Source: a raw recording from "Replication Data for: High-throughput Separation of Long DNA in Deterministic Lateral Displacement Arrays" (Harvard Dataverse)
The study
The authors push purified, dye-stained DNA through micropillar arrays by pressure. In such arrays, objects above a critical size should be shifted sideways at successive pillars while smaller ones follow the flow. They test how DNA length, concentration and flow speed affect sideways position. There are no cells or enzymes; transport is passive.

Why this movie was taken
It is one of many recordings, each at one pressure, made to measure how DNA is distributed across the array at inlet and outlet. Here 5 kbp fragments at 32.7 µg/mL, in 5x TE with 3% beta-mercaptoethanol and Pluronic, are driven at 50 mbar (about 270 µm/s in the gaps). The view is the outlet region; flow is inferred to run bottom to top. Sample enters along one side beside DNA-free buffer. Grey is widefield fluorescence of a YOYO dye bound to DNA; pillars are unstained (pitch about 18 µm, gaps 2.8 µm). 10x, 1.6 µm/pixel, field about 819 µm. 220 consecutive frames, 32.5 ms apart, from 26.41 to 33.52 s of a 60 s recording; flow start unknown. Contrast is fixed, with slight smoothing and gamma 0.7; single 5 kbp molecules are not expected to be resolved.

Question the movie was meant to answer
Where across the array width does this DNA lie at the outlet, and is that distribution steady over time?

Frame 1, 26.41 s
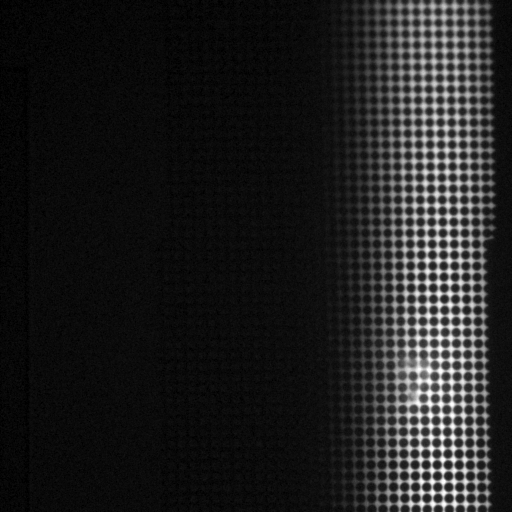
Stained DNA is being carried by pressure-driven flow through a forest of pillars, next to DNA-free buffer. At each pillar the stream splits. A molecule that behaves as small follows its streamline and weaves through with no net sideways shift, while one above the critical size is bumped along the tilted pillar rows. Here the pillar columns lean away from the DNA-side wall in the inferred flow direction, so bumping should carry DNA across into the buffer. A relaxed 5 kbp coil probably has a radius a little under 0.2 µm, far below the 2.8 µm gap; the critical size is smaller than the gap, but the coil still probably follows the flow. The recording tests where this DNA exits and whether that position holds.

The DNA already forms a continuous band against one wall, so the outlet filled before this frame. YOYO signal is strong across about ten gaps, then fades over several more columns, leaving most of the array dark. This fits little displacement, with diffusion and dispersion probably softening the inner edge, although the inlet is needed to confirm it. A hazy patch spans a few pillars on the inner flank. It may be clumped DNA or out-of-focus debris, and one frame cannot tell whether it moves. Nor can it show steadiness.

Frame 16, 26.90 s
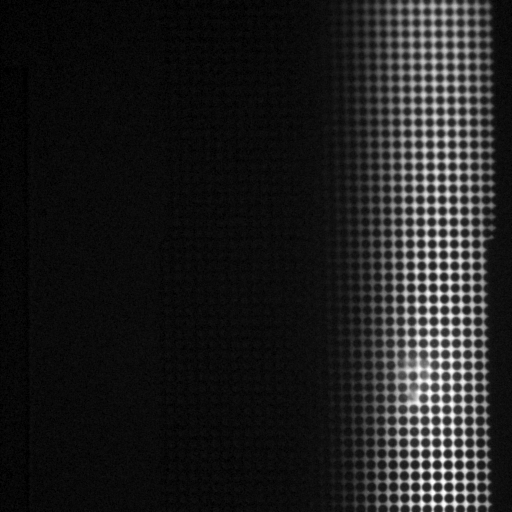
The DNA band holds its position and profile over this half second: the YOYO signal stays strong over the same columns beside the wall and fades across the same inner columns. This fits a steady state, in which DNA leaving each gap is replaced by an equal supply from upstream. The stream is moving, though: faint brightness variations of about 1% drift downstream along the pillar columns, at roughly 160 µm/s here, which confirms the inferred flow direction. Single molecules are unresolved, so these are probably chance differences in how many molecules share a spot. Half a second is too short to judge longer-term stability.

The hazy patch keeps its place and shape while DNA passes at least a few pillar rows, so it is not a clump travelling freely. In other recordings of this DNA the same pillars glow too, but only as far as the stream reaches them and in proportion to the DNA beside them. The patch is therefore probably a flaw where DNA solution lies over damaged or poorly sealed pillars, rather than stuck DNA. The band downstream shows no clear shadow or sideways shift, so the patch is not visibly diverting DNA.

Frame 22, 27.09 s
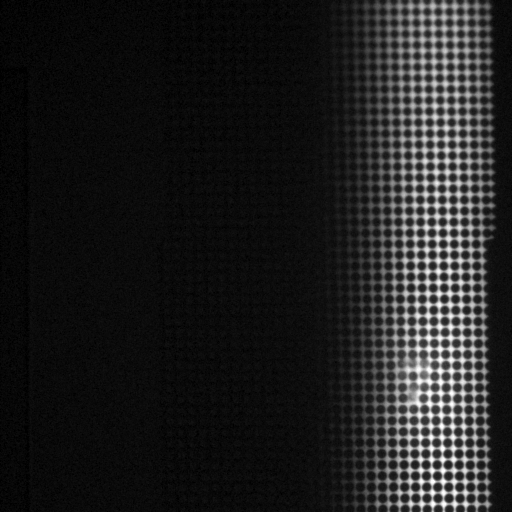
The DNA distribution did not visibly change over this 0.2 s: the YOYO band keeps the same columns and inner fade, and the hazy patch remains fixed, so supply from upstream still appears to match outflow. The faint variations in the stream keep drifting downstream, covering about two pillar rows, so this interval adds little to the test of long-term stability.

The band's straight inner edge is weak evidence against bumping. The columns drift by only about one pitch over the whole field, as the stepped pillar edge at the wall shows, so even fully bumped DNA would move sideways only slightly within this view. Its closeness to the wall after the full array is more telling, but still needs the inlet for comparison.

The band is somewhat dimmer toward its downstream end. The DNA-free side dims there as well, so uneven illumination is a likelier cause than loss of DNA.

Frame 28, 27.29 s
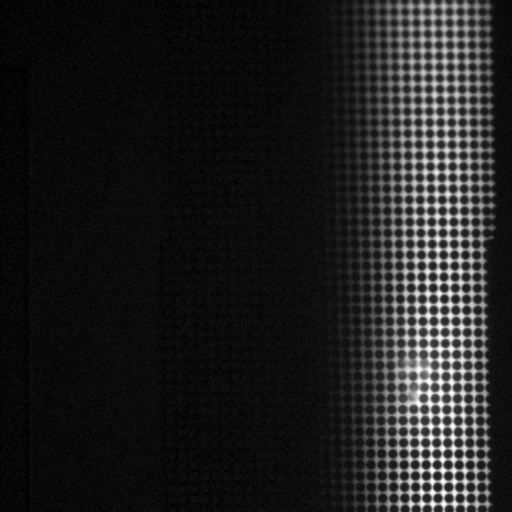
The DNA stream again shows no visible change: the YOYO band keeps its columns and inner fade, and the hazy patch stays fixed, so outlet supply remains steady over this 0.2 s.

The stable fade still says something about how the band spreads. A 5 kbp molecule probably diffuses at roughly 2 µm²/s, so it would wander sideways only about a micrometre in this interval, and probably less than one pillar pitch while crossing the whole field. The inner fade spans several columns, so most of that spread must have arisen upstream, either during the longer passage through the array or at the inlet. Repeated splitting and mixing around pillars may add to diffusion, but this view cannot separate these.

DNA is also clearly depleted beside the wall. The stream is densest about 80 µm in, and the second column from the wall carries roughly 30% less. In the matching recording at ten times the pressure the stream is densest at the wall, so the dip here is not an effect of illumination or blur. Partial displacement of DNA away from the wall would cause it, as would buffer entering along the wall at the inlet.

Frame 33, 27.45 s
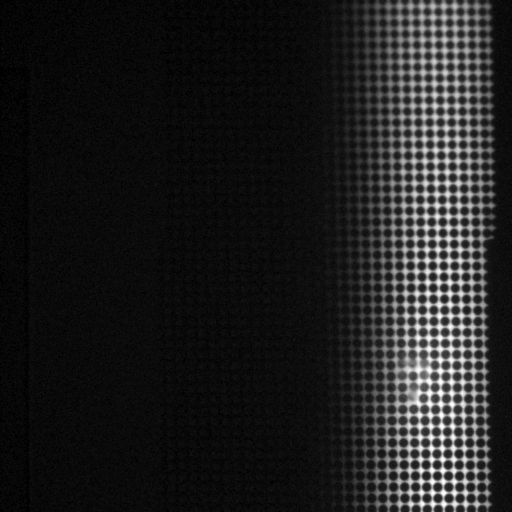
The DNA stream stays steady over this 0.16 s: the YOYO band keeps its columns and inner fade, and the hazy patch stays in place. At the roughly 160 to 200 µm/s at which its faint variations drift, typical DNA has moved about 200 µm since the first frame, a quarter of the field, so much of the DNA now in view was here at the start.

The band's smoothness also says something about how the molecules interact. In other work, DNA ten times longer, at 400 µg/mL and about four times its overlap concentration, forms waves in pillar arrays at high flow speed, as crowded, stretched molecules make the fluid elastic (PMC10893274). None appear here. At 32.7 µg/mL, 5 kbp coils are probably at least fivefold below the concentration at which they overlap, and they probably relax within a few milliseconds, so they should stretch only briefly, if at all, in the gaps. Mostly separate coils following the flow would fit, although fluctuations finer than the optical resolution would be missed.

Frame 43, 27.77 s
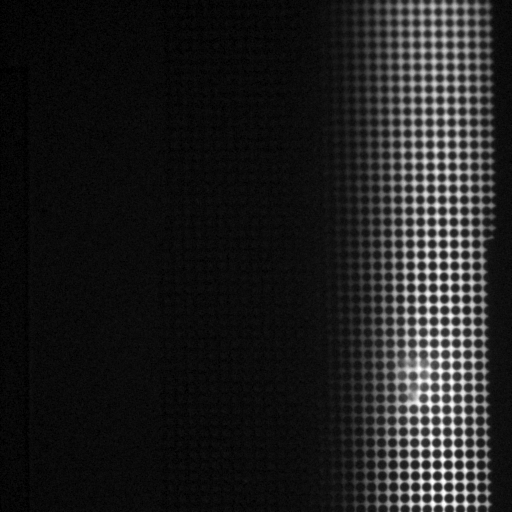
The main DNA stream is still steady over this 0.3 s: the YOYO band keeps its columns and inner fade, and the hazy patch has not moved, changed shape or visibly grown. Supply from upstream still appears to match outflow.

Something new now travels on the buffer side. From about 27.5 s a faint bright speck enters at the upstream end, some 390 µm from the DNA-side wall and well beyond the band's inner fade, and moves downstream at about 150 µm/s. It is probably a clump of DNA or a much longer molecule, though fluorescent debris would look alike.

Photobleaching could also have explained the downstream dimming, since flowing molecules gather more light exposure as they cross the field. The DNA-free side dims downstream by about a third, though, and the same DNA driven over ten times faster dims nearly as much as this stream does. Uneven illumination therefore explains most of the gradient, leaving bleaching only a small part.

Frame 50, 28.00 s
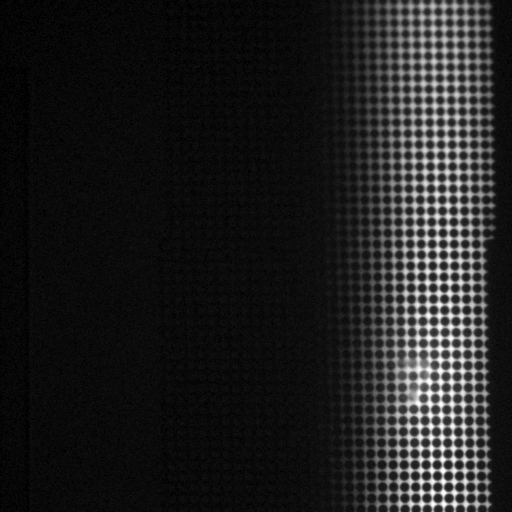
The DNA stream did not visibly change over this 0.23 s: the YOYO band keeps its columns and inner fade, and the hazy patch stays fixed. The band does not spread into the buffer side, where the single bright speck keeps moving downstream at about 180 µm/s.

How strong a test of steadiness this is depends on how fast the molecules really advance. The stated 270 µm/s applies in the gaps, where the fluid is squeezed, and between rows the flow should slow. The faint variations in the stream drift at about 200 µm/s on average over many rows, so typical DNA has advanced roughly 320 µm, or about 18 rows, since the first frame and needs around 4 s to cross the field. About two-fifths of the through-flowing DNA has therefore been replaced. Any supply change reaching the field since the start should appear first at its upstream end, where the band is also unchanged.

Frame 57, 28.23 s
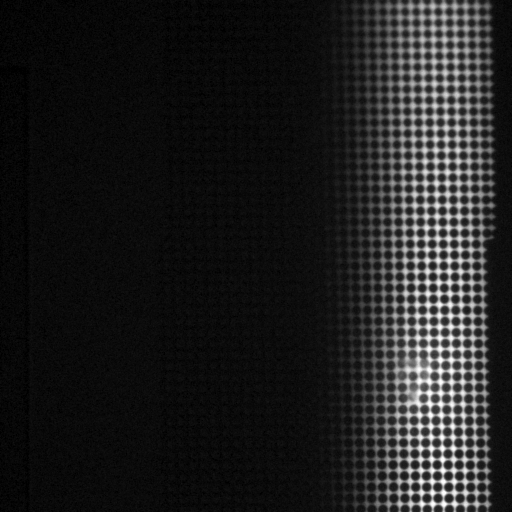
The DNA stream stays steady over this 0.23 s: the YOYO band keeps its columns and inner fade, the hazy patch stays fixed, and no disturbance enters from upstream. The speck on the buffer side continues downstream.

The unchanging band offers a local test of bumping at the stepped wall. There the wall sets back as the leaning columns move away from it, opening extra space. Fully bumped DNA would stay in its own column lane and leave the new space filled mainly with DNA-free fluid. The result is mixed. The first two wall pockets past the step hold clearly less DNA, about a third less than the pockets after them, and from the third pocket the signal is steady to the outlet end. DNA therefore does enter the new space within a few rows, which argues against full bumping, while the short depleted stretch leaves room for partial displacement or slow filling from weak flow in the corner. Recordings at ten times this concentration show little such depletion beyond the corner itself.

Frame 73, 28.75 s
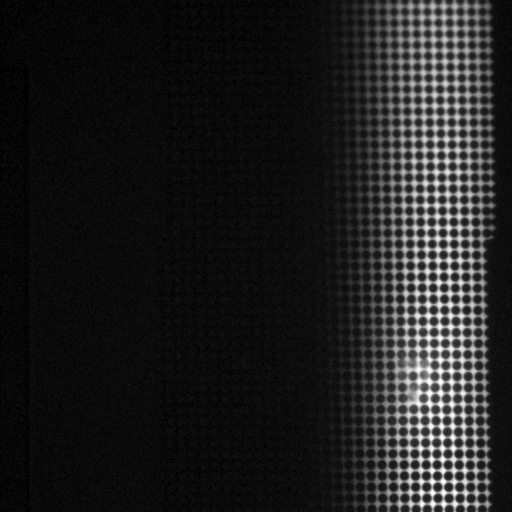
The DNA stream stays steady over this half second: the YOYO band keeps its columns and inner fade, and the hazy patch stays fixed. At the roughly 200 µm/s drift of its faint variations, more than half of the DNA in view has been replaced since the first frame, so the steadiness now rests largely on newly arrived molecules.

The dark buffer side also speaks to sample purity. If an appreciable fraction of the sample were much longer DNA or clumps above the critical size, the pillars should have bumped them away from the rest, giving a second band or a distinct shoulder. The signal instead falls smoothly from one band, so most DNA behaves as one population. The fluid is not free of larger objects, though: the bright speck is still crossing the buffer side at about 230 µm/s, keeping to one lane between pillar columns and so shifting sideways with their lean, as a bumped object should. It is probably a rare clump or long molecule. The very faint pillar texture elsewhere may be scattered light rather than DNA.

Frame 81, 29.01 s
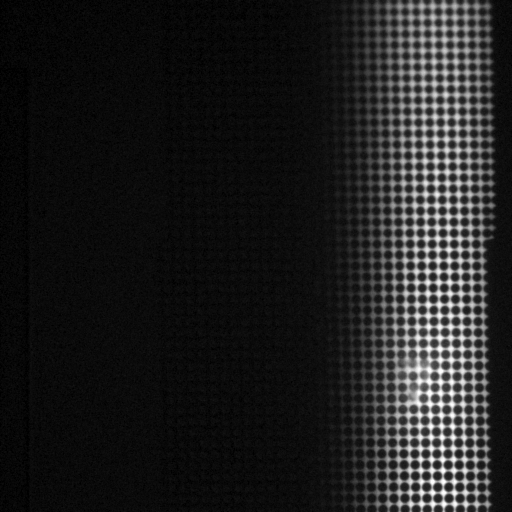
The DNA stream stays steady over this quarter second: the YOYO band keeps its columns and inner fade, and the hazy patch stays fixed. At the roughly 200 µm/s drift of its faint variations, somewhat over three-fifths of the DNA in view has now been replaced since the first frame. The bright speck continues along its lane on the buffer side.

The steadiness also bears on the array's plumbing. A change in DNA supply must travel in with the fluid, but a gap blocking or clearing inside the field would redirect nearby flow almost at once. DNA would then follow the new paths within a fraction of a second, bending the inner fade or leaving a brighter or darker streak downstream. No such change appears, even beside the patch, so no sizeable blockage seems to be forming or clearing here. The Pluronic coating probably helps by limiting DNA sticking. Inside the uniform core of the band, a small detour would be hard to see, because DNA would replace DNA.

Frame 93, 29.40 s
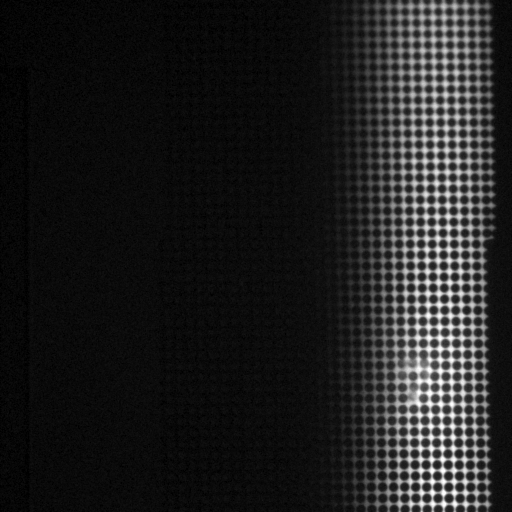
The DNA stream stays steady over this 0.4 s: the YOYO band keeps its columns and inner fade, the hazy patch stays fixed, and no disturbance enters with the new DNA. The bright speck keeps moving downstream on the buffer side.

DNA also occupies the sheltered spaces between successive pillars in a column, where YOYO signal equals that in the flow gaps beside them. Fluid there should move far more slowly, so DNA probably enters partly by diffusion over several seconds. The signal fits pockets that filled before the movie began and now exchange DNA in balance with the stream. In other work, elastic DNA solutions at high concentration can form vortices and DNA-depleted zones between pillars (PMC10603618). No such pattern is visible here, though blur across these narrow spaces limits the comparison.

This limits any replacement estimate: at roughly 200 µm/s about three-quarters of the DNA in the main through-flow is new since the first frame, but DNA in the sheltered spaces probably turns over more slowly.

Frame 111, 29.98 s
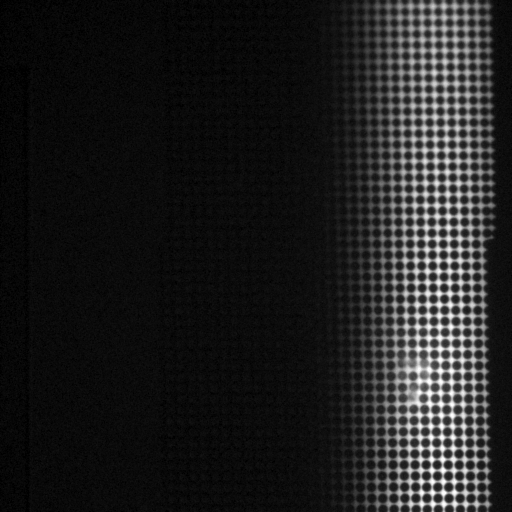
The DNA stream stays steady over this 0.6 s: the YOYO band keeps its columns and inner fade, and the patch stays fixed. At roughly 200 µm/s, most of the through-flowing DNA, probably more than four-fifths, has been replaced since the first frame. On the buffer side the bright speck moves on at about 275 µm/s, and a much fainter one enters upstream near 29.9 s.

There is a limit to what the band's steadiness shows. In slow laminar flow, the DNA stream's width depends mainly on how the sample and buffer share the total flow, not on how fast both move. If the same pressure drives both inlets, a modest pressure drift would slow or speed them together and leave the band almost in place. Its brightness reports DNA per volume, so that would hardly change either. The stable band therefore argues for a constant sample-to-buffer balance and DNA concentration. Speed has to be read from the faint variations carried in the stream, which still drift at between about 60 and 290 µm/s, with no clear change so far; this wide spread probably reflects fast fluid mid-channel and slow fluid near the floor, roof and pillars.

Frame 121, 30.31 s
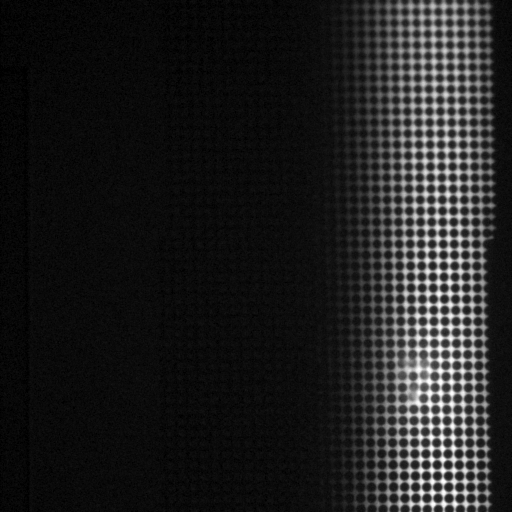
The DNA stream stays steady over this third of a second: the YOYO band keeps its columns and inner fade, and the patch stays fixed. At roughly 200 µm/s, nearly all DNA in the faster lanes has now been replaced since the first frame. The bright speck keeps to its lane on the buffer side, at about 290 µm/s.

The width of the stable fade gives a rough check on what spread the DNA. With the display contrast undone, the signal falls from 90% to 10% over roughly 100 µm, a standard deviation near 38 µm. At the guessed 2 µm²/s, diffusion alone would need about six minutes to produce that from a sharp boundary, or some 7 cm of travel at the measured drift speed. If the array is shorter, splitting and mixing around pillars, or a boundary already broad at the inlet, must contribute. In the matching recording at ten times the pressure, the fade is about a third narrower, so part of the spread does depend on time in the array.

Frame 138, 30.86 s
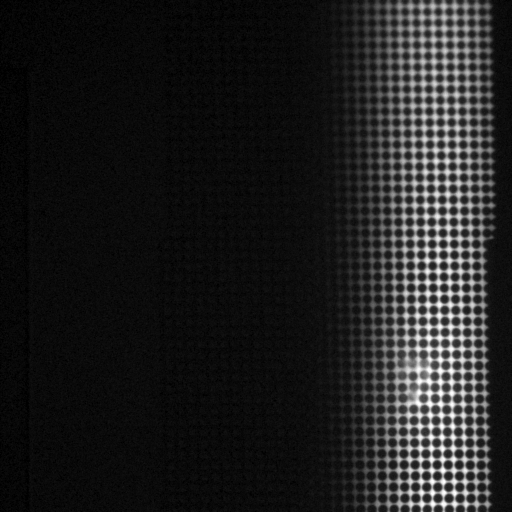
The DNA stream stays steady over this 0.55 s: the YOYO band keeps its columns and inner fade, and the patch stays fixed. At roughly 200 µm/s, typical DNA now crosses the whole field in less time than the movie has run, so most of the through-flow is new; only slow DNA near the device surfaces remains from the start.

What decides bumping is not the gap itself but the smaller critical size, set by the gap and the tilt. The pillar columns here lean by roughly one part in fifty. An empirical rule for rigid spheres in other arrays then gives a critical diameter near 0.6 µm, and particles near that size can move in an intermediate mode, only partly displaced (PMC7770818). A relaxed 5 kbp coil is probably 0.3 to 0.4 µm across, so it should still follow the flow, but with a modest margin. That fits a band lying near the wall yet densest a few columns in. The bright speck shows the other outcome: it has nearly crossed the field in a single column lane, carried toward the far side by the columns' lean.

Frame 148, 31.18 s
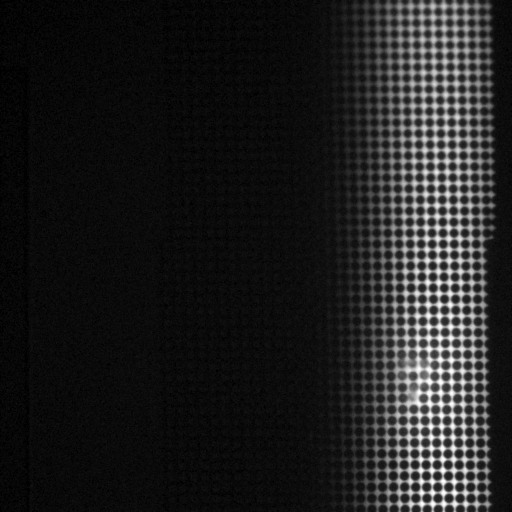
The DNA stream stays steady over this third of a second: the YOYO band keeps its columns and inner fade, and the patch stays fixed. The bright speck leaves at the downstream end near 31.15 s. It took about 3.6 s to cross, an average near 230 µm/s, and moved sideways about 20 µm away from the DNA-side wall, matching the one-pitch lean of its column lane. The array is therefore bumping at least this object, which makes it a useful contrast with the DNA band.

The stated concentration helps explain the band's smoothness. At 32.7 µg/mL, undiluted sample holds about six 5 kbp molecules per cubic micrometre, spaced roughly half a micrometre apart. An area one pillar pitch across, through a channel probably several micrometres deep, therefore holds thousands of molecules, and chance alone should vary its brightness by about 1%. That is close to the faint variation seen drifting downstream, and fits mostly separate coils carried passively by the fluid, without visible waves.

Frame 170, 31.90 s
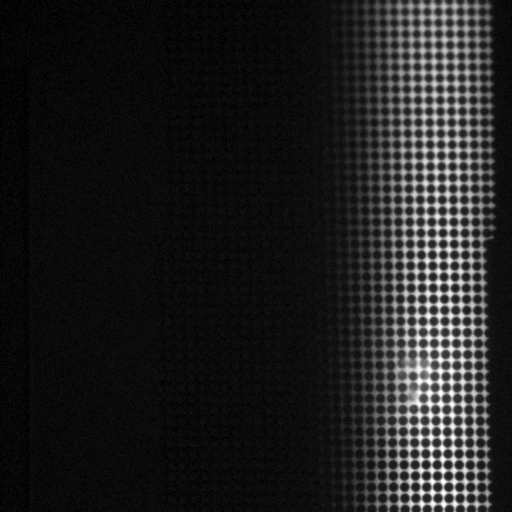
The DNA stream stays steady over this 0.7 s: the YOYO band keeps its columns and inner fade, and the patch stays fixed. At roughly 200 µm/s, the faster lanes have now been refilled more than once since the first frame. Around and well downstream of the patch, the stream is therefore mostly new molecules, yet they still show no shadow or sideways shift there. No new bright speck enters the buffer side in this interval.

The flow may still deform individual coils. Fluid in a 2.8 µm gap at 270 µm/s is sheared at probably several hundred per second near the pillar walls, so a coil relaxing in a few milliseconds sits near the threshold where flow begins to deform it. Molecules skimming the pillars may therefore stretch briefly, then recover between rows. Single coils are unresolved, so the frames cannot show this, but any such deformation is not visibly changing the band over time.

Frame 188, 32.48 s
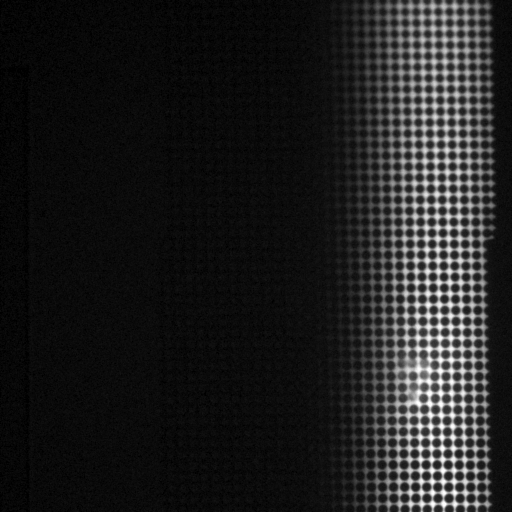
The DNA stream stays steady over this 0.6 s: the YOYO band keeps its columns and inner fade, and the patch stays fixed. Through-flowing DNA still drifts at roughly 200 µm/s, so the fast lanes hold none of the molecules seen in the first frame, while DNA in sheltered spaces and near surfaces turns over more slowly.

The buffer side is busier. Near 32.0 s two more bright specks enter upstream, about 370 and 280 µm from the DNA-side wall, both beyond the band's fade. The farther one follows much the same path as the earlier speck but more slowly. They are probably again rare clumps or long molecules that the pillars have bumped away from the main stream.

The wall step adds a small test for trapping. DNA gives a short, thin signal in the corner there, probably a narrow slot where flow is weak. If molecules were sticking or being caught, this corner should gradually brighten, but it has not visibly done so. That fits passive exchange with the stream, though slow build-up could be missed.

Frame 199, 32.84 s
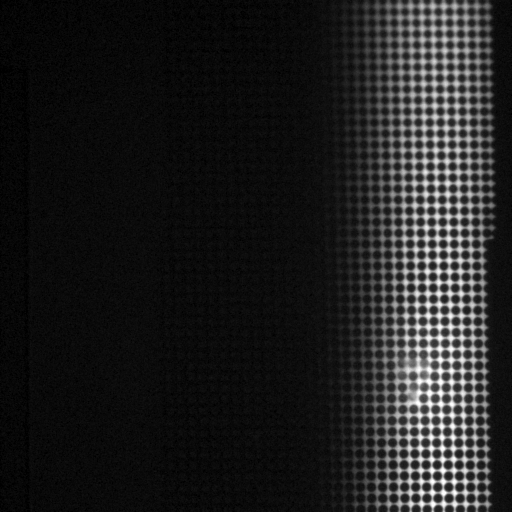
The DNA stream stays steady over this 0.36 s: the YOYO band keeps its columns and inner fade, and the patch stays fixed. The two bright specks on the buffer side keep moving downstream, slower than the first one did.

DNA's share of the outlet can now be estimated. The faint pillar texture on the buffer side stops at an edge about 530 µm from the DNA-side wall, where a step mirrors the one at the near wall. That edge is probably the true far side of the array, some 30 columns across, with pillar-free material beyond it. The DNA stream stays above half its peak out to about 150 µm, a bit over a quarter of the array, and has faded to 5% by about 240 µm, a little under half. With columns leaning one part in fifty, each centimetre of full bumping would shift DNA about 200 µm, enough to clear most of that strong zone. If the array is at least that long, DNA still near the wall argues that most molecules were not fully bumped. The array length and inlet profile are needed to confirm this or exclude a smaller shift.

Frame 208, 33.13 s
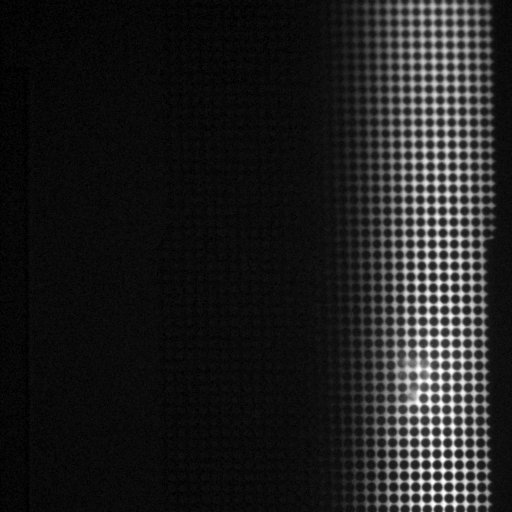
The DNA stream stays steady over this 0.3 s: the YOYO band keeps its columns and inner fade, and the patch stays fixed. Through-flowing DNA still drifts at roughly 200 µm/s, and the two bright specks continue downstream on the buffer side.

There is a limit to what the signal says about the molecules. YOYO glows strongly only when bound to DNA, and at a fixed dye loading its brightness follows total base pairs rather than the number or length of molecules. Fragments shorter than 5 kbp would also be below the critical size and travel in the same band, so the movie cannot show that the DNA is intact. Breakage is unlikely, since the estimated shear is probably far too gentle to snap 5 kbp DNA. The band's position therefore fits small coils carried mainly with the fluid, but does not confirm their length. The specks, being brighter than their surroundings and far outside the band, probably contain much more DNA than one 5 kbp molecule, unless they are debris.

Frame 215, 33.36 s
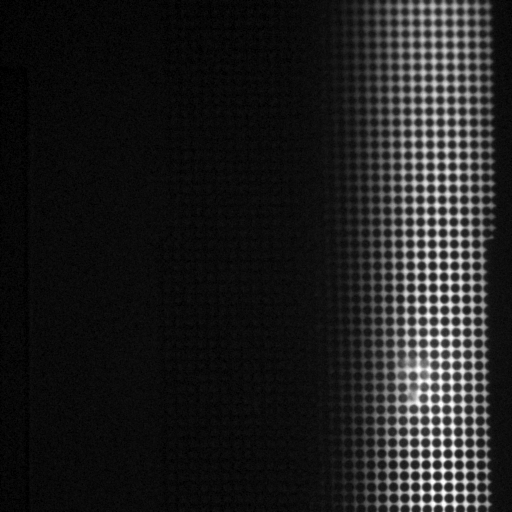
The DNA stream stays steady over this 0.23 s: the YOYO band keeps its columns and inner fade, and the patch stays fixed. The two bright specks are still in view on the buffer side.

The array itself may contribute to this calm. The faint variations in the stream travel at anything from about 60 to 290 µm/s, so DNA that entered together should reach the outlet spread out in time, with molecules near surfaces or in sheltered spaces arriving last. A brief stutter in supply at the inlet would probably be blurred before arriving here. The outlet therefore tests slow changes in supply and sudden local disturbances better than brief inlet fluctuations. Within those limits, the DNA occupies a stable stream near its wall, as expected for coils mostly below the critical size, while drift beyond these 7 s remains untested.

